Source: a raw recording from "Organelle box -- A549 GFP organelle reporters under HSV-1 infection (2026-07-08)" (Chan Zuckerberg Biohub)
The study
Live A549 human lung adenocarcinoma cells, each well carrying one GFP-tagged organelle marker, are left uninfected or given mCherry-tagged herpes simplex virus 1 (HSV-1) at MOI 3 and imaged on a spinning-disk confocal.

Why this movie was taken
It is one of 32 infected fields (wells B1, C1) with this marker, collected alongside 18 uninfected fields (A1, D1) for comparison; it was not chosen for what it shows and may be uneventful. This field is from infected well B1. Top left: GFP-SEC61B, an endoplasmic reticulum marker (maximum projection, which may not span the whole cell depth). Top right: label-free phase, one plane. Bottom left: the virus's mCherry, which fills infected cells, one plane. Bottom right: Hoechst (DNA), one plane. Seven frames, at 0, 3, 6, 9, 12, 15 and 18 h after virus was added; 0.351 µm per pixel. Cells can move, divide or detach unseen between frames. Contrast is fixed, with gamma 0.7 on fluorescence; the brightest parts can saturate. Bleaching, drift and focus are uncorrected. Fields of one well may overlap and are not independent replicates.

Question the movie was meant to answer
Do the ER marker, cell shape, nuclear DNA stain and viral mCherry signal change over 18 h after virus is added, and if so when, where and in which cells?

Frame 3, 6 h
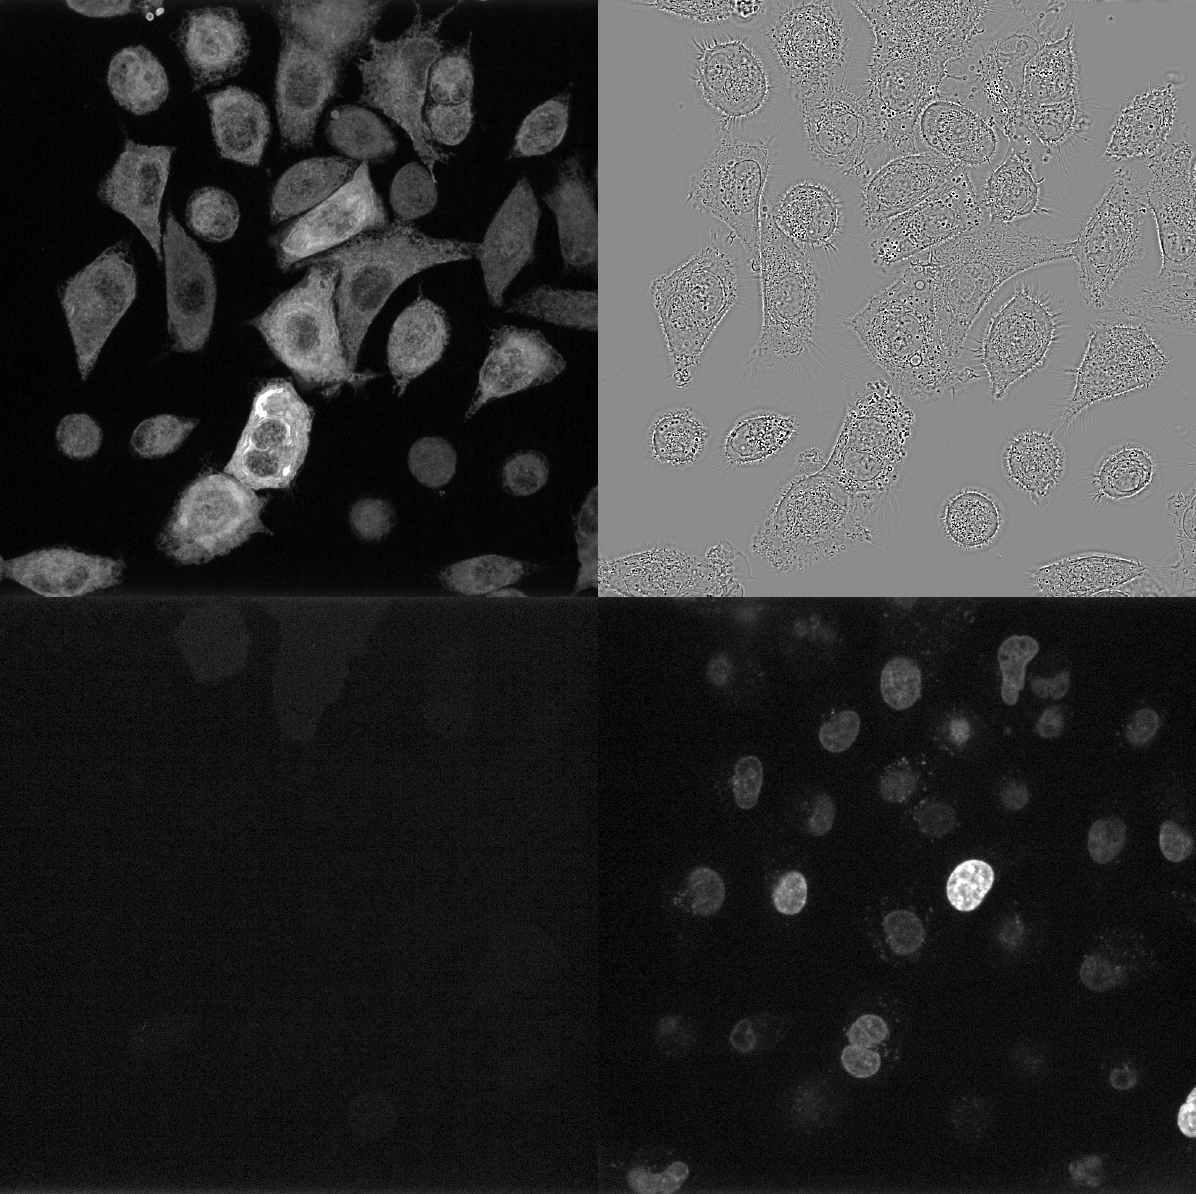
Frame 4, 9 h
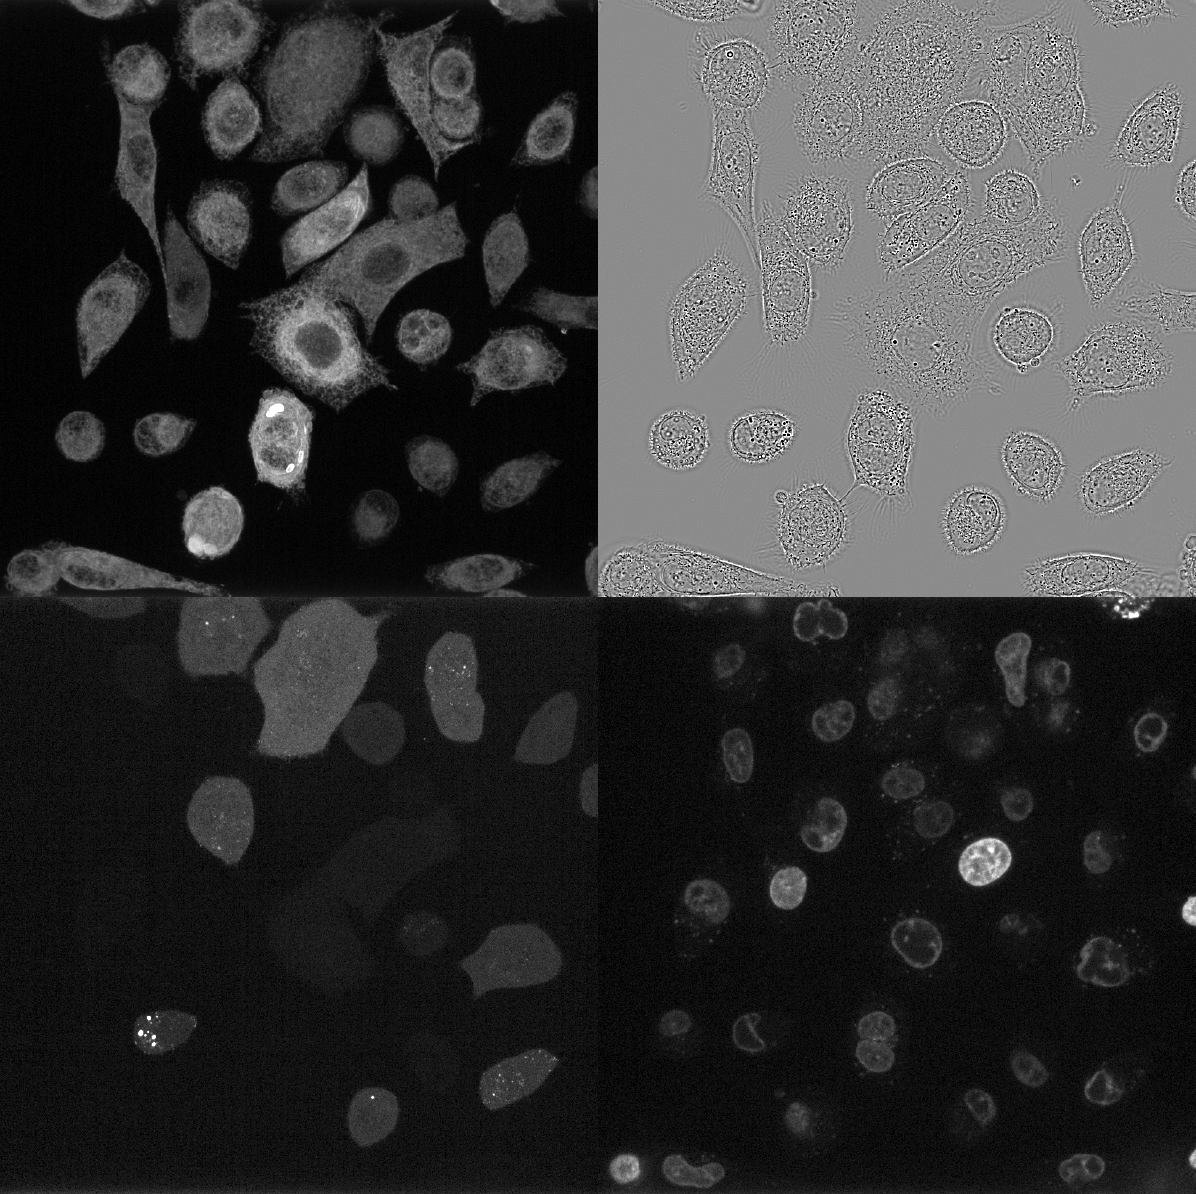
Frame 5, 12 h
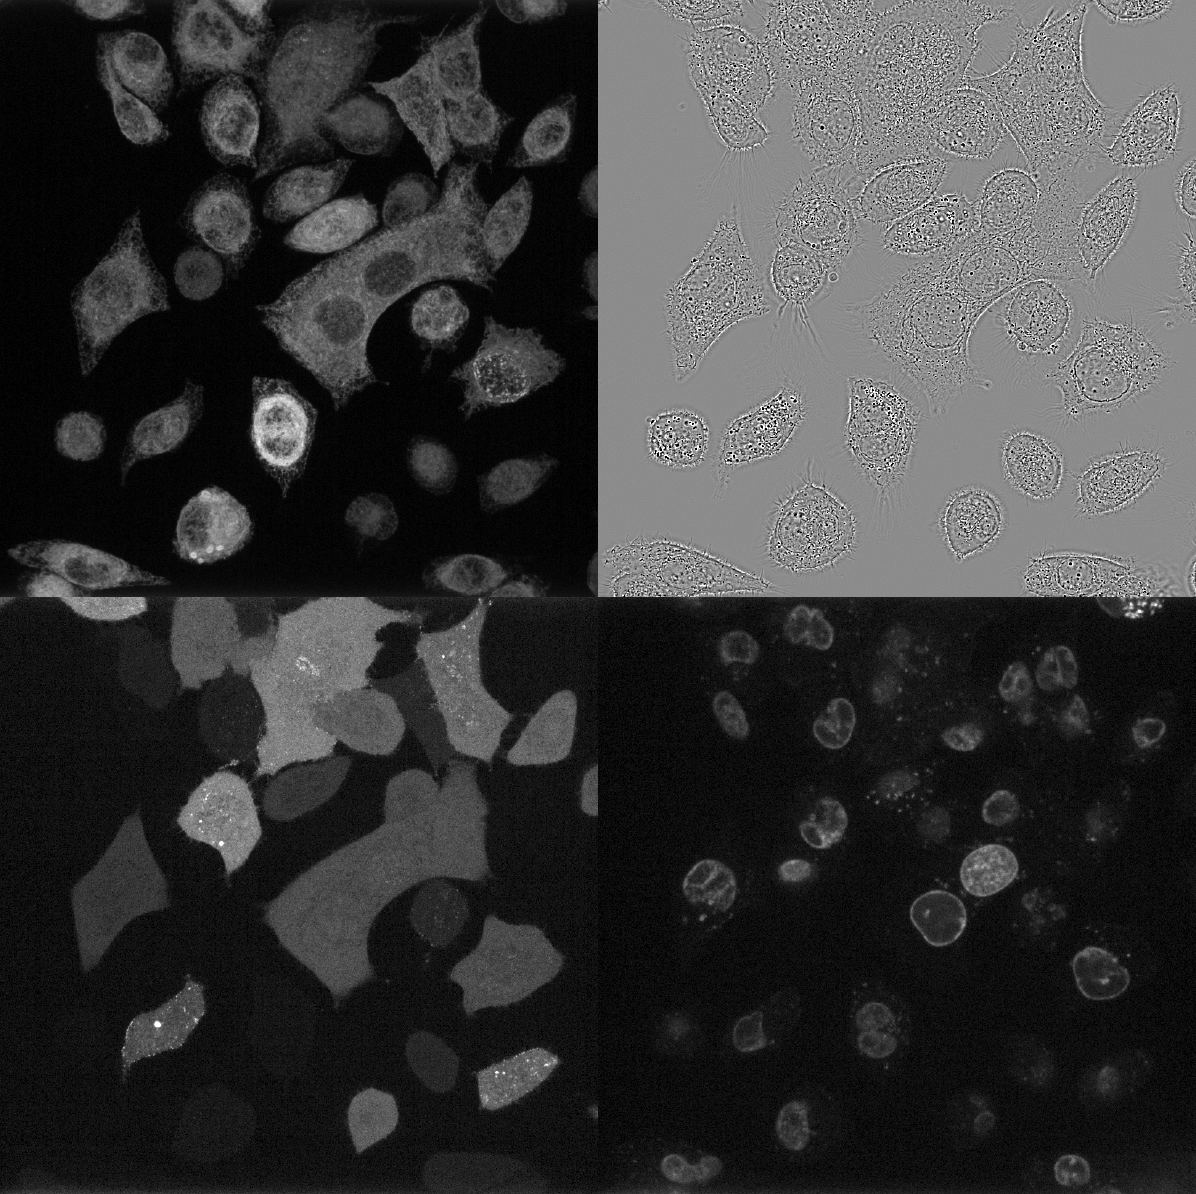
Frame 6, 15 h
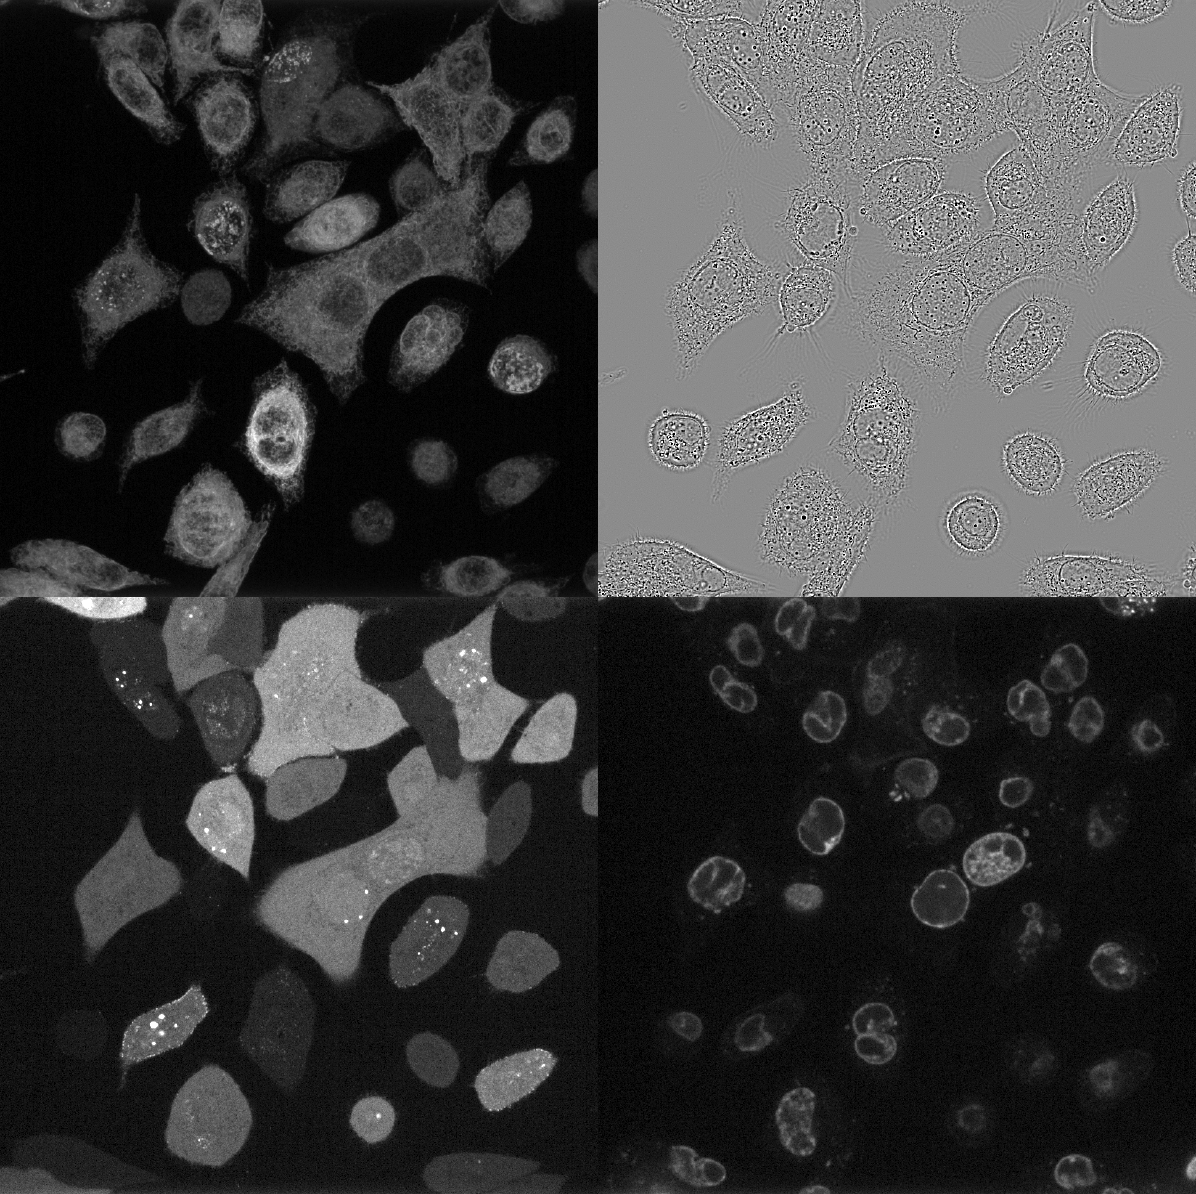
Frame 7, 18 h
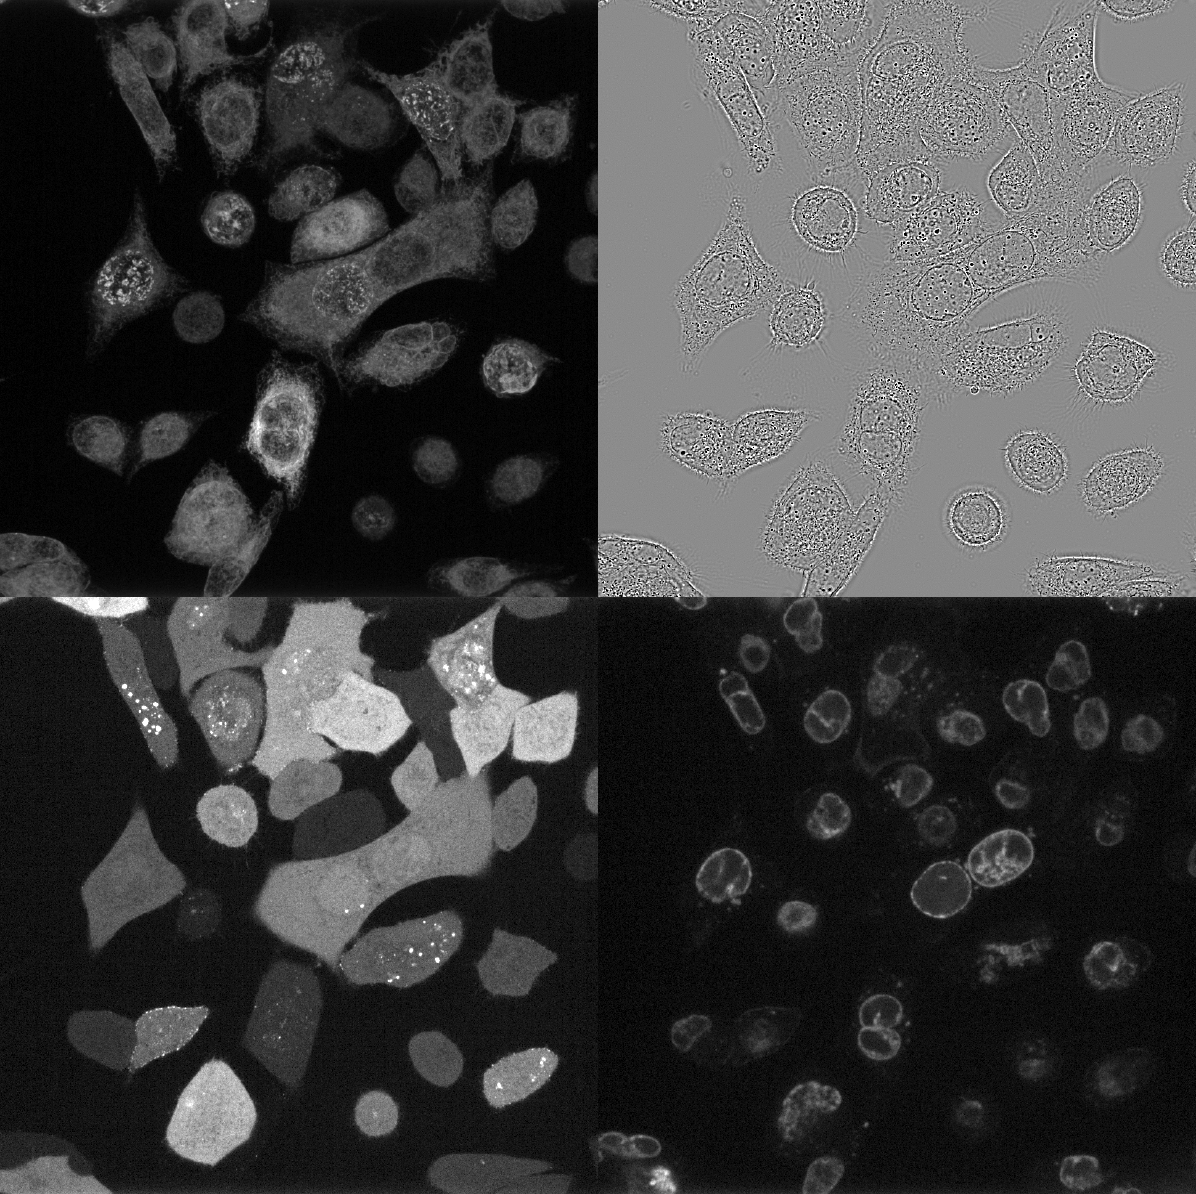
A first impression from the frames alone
ER marker puncta form over one nucleus and spare another in the same apparent cytoplasm. Frames: GFP-SEC61B gathers into discrete puncta over one hollowed nucleus at 12 h and over several by 15-18 h. In two multinucleate bodies it covers one nucleus but not its partner. Whole-cell mCherry does not predict it: a bright cell beside the binucleate cell keeps diffuse ER, while a dimmer cell becomes punctate. Knowledge: HSV-1 capsids leave through the nuclear envelope, which is continuous with the ER. Inference: the trigger is local to a nucleus, such as advanced replication, nuclear egress or outer-membrane/ER remodelling, rather than a diffusible stress state. The projection cannot say whether the puncta lie in the envelope, in overlying ER or in infoldings. Only two bodies show the contrast.

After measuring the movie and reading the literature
ER clumps on one nucleus, not its neighbour
In herpes-infected lung cells an ER membrane protein gathers late into bright specks over some nuclei, and in 3 of the 13 multinucleate bodies counted one nucleus was speckled while its partners were clear or nearly so, perhaps because the nuclei came from cells at different stages of infection.

What the claim most needs cannot be run here: z-stacks to place the specks, a test of ER continuity, and blockade of replication or egress. The proposed cause is therefore untested.

What is seen is solid but limited. GFP-SEC61B stays reticular to 9 h in the main field, then forms bright specks over one nucleus at 12 h and several by 18 h. Specks over nuclei appear in 3 of 3 other infected movies and 0 of 2 uninfected ones by eye. A nucleus-restricted score gives 35/130 against 2/80 at 18 h, but is not significant at 15 h. A whole-field cluster search did not separate infection from control, because it counts peripheral ER.

The nucleus-to-nucleus contrast holds in 3 of 13 multinucleate bodies: 10 vs 0 spots in the central body, 8 vs 2 in the top body, and 6 vs 0 vs 0 in C_1_6. One body has both nuclei punctate, and nine have none. The result in the three survives shifting the discs, and in uninfected binucleate cells ten nuclei score 0-1. The second top nucleus is late, not exempt, and the central contrast is caught only in the last frame.

The central body arises by fusion: two cells with twofold different ER signal at 9 h share near-equal GFP and mCherry at 12 h. Its punctate nucleus was already hollow at 9 h, and its partner was not. In C_1_6 viral mCherry at 6 h is seen only on the side where the punctate nucleus later appears. So nuclei may simply keep the infection stage they had before fusion. This needs no continuing local trigger, and I consider it the best explanation. It weakens the first reader's inference without excluding it.

Evidence against a simple 'advanced nucleus' rule remains: hollowing does not separate punctate from smooth nuclei at 18 h, and several hollow nuclei stay smooth. Chance placement of five punctate nuclei among 32 would also give about four unequal bodies. The data fit independent nuclei but are too few to prove independence.

The projection could not by itself create puncta that appear late and spare neighbours, but it cannot tell envelope, infoldings or overlying ER apart, and could hide puncta outside the stack.

No paper comes with the record. The nearest opened paper shows VAPA puncta through KSHV-infected nuclei, read as nucleoplasmic reticulum (PMC12548478). What is left as new is SEC61B in live HSV-1 infection and three unequal syncytia, subject to a search limited to open papers. I call it a new case of known herpesvirus envelope remodelling. Blind scoring of the archive's 3D stacks would decide where the specks lie.

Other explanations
1. A continuing nucleus-local trigger (replication, egress, envelope remodelling), the first reader's view: compatible, but not separable from pre-fusion history here. About 25% as a cause beyond that history.
2. Puncta lie in ER or vesicles over the nucleus, not in the envelope: the projection cannot exclude it, and in C_1_6 some extend beyond the Hoechst disc. For envelope: confinement to the nuclear outline in diamond, wedge and central cells. About 30%.
3. Focus or projection hides puncta on the partner: central nuclei have sharp rims in one Hoechst plane, but GFP stack limits are unknown. About 10% central, 20% C_1_6 (nuclei at different depths).
4. Overlapping unfused cells: GFP and mCherry equalisation argues against; about 5% central, 15% top and C_1_6.
5. Chance: placing 5 punctate nuclei at random among the 32 gives a mean of 4.33 unequal bodies (5-95%: 3-5), and at least one fully punctate body in 16.5% of draws. The observed 3 unequal and 1 full fit independent nuclei. This is no evidence for synchrony, but with so few events it cannot prove autonomy.
6. Diffusible stress alone: disfavoured by 3 bodies, below 15%; it may still be permissive in all.
7. Bleed-through or marker aggregation: no spatial correlation with mCherry, not seen in controls; below 5%.

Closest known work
Nearest, PMC12548478 (opened, passages): KSHV lytic cells; the ER protein VAPA forms bright puncta and tubules through the nucleus at 96 h after reactivation, read as nucleoplasmic reticulum. Same: ER protein becoming punctate over infected nuclei late. Differs: KSHV, fixed cells, VAPA; passages read do not compare nuclei in one cytoplasm. Left as new: SEC61B in live HSV-1-infected cells, and unequal nuclei in 3 fused bodies.
PMC8412291 (opened, passages): HSV-2 egress complex in transfected cells deforms the nuclear envelope inwards or outwards; no SEC61B.
PMC6681629 (opened, passages): HSV-1 lacking Us3 makes nuclear membrane folds by EM; mutant and static.
PMC6406291 (opened, passages): VAPB NE:ER ratio rises 1.18 to 1.80 in HSV-1 infection; rim enrichment, not clusters.
PMC6080407 (opened, passages): nuclear envelope, ER and Golgi continuity by EM.
PMC5676043 (opened, passages): live imaging of 400 tagged proteins in HSV-1; relocalisation of SLTM and YTHDC1; no match for Sec61.
PMC7948757 (opened, one passage): staged live HSV-1; passage concerns Golgi and mitochondria.
PMC8402719 (opened): no match for Sec61.
Abstracts only: PMC6832731, PMC8673650, PMC4664973, PMC7616147.

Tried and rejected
Whole-field automated search for spot clusters failed as a test: it finds more in uninfected fields (18 and 13 at 18 h) than infected (5-11), because it counts lacy peripheral ER and debris. A field-wide spot density at a low threshold also failed. The infected-control difference therefore rests on the nucleus-restricted score and on viewing the movies.
That nuclear score has a background: 20 control hits over all frames, up to 4 nuclei per field (4/40 in A_1_5 at 12 h).
mCherry as predictor: rho 0.15, p=0.08 (n=130); punctate median 0.317 vs 0.215, p=0.13. Not predictive, though a weak positive link is not excluded. Low surrounding GFP goes with a higher score (rho -0.27), a possible bias of the relative measure or an effect of cell rounding.
Hollowing as predictor: inconsistent.
C_1_4 lower-right punctate pair: two cells, rejected.
Body selection and nuclear discs were by hand and not blind; some bodies are inferred from uniform mCherry.
Not possible here: z-stacks, capsid, lamin or ICP8 markers, inhibitors, egress mutants, bleaching test of ER continuity.

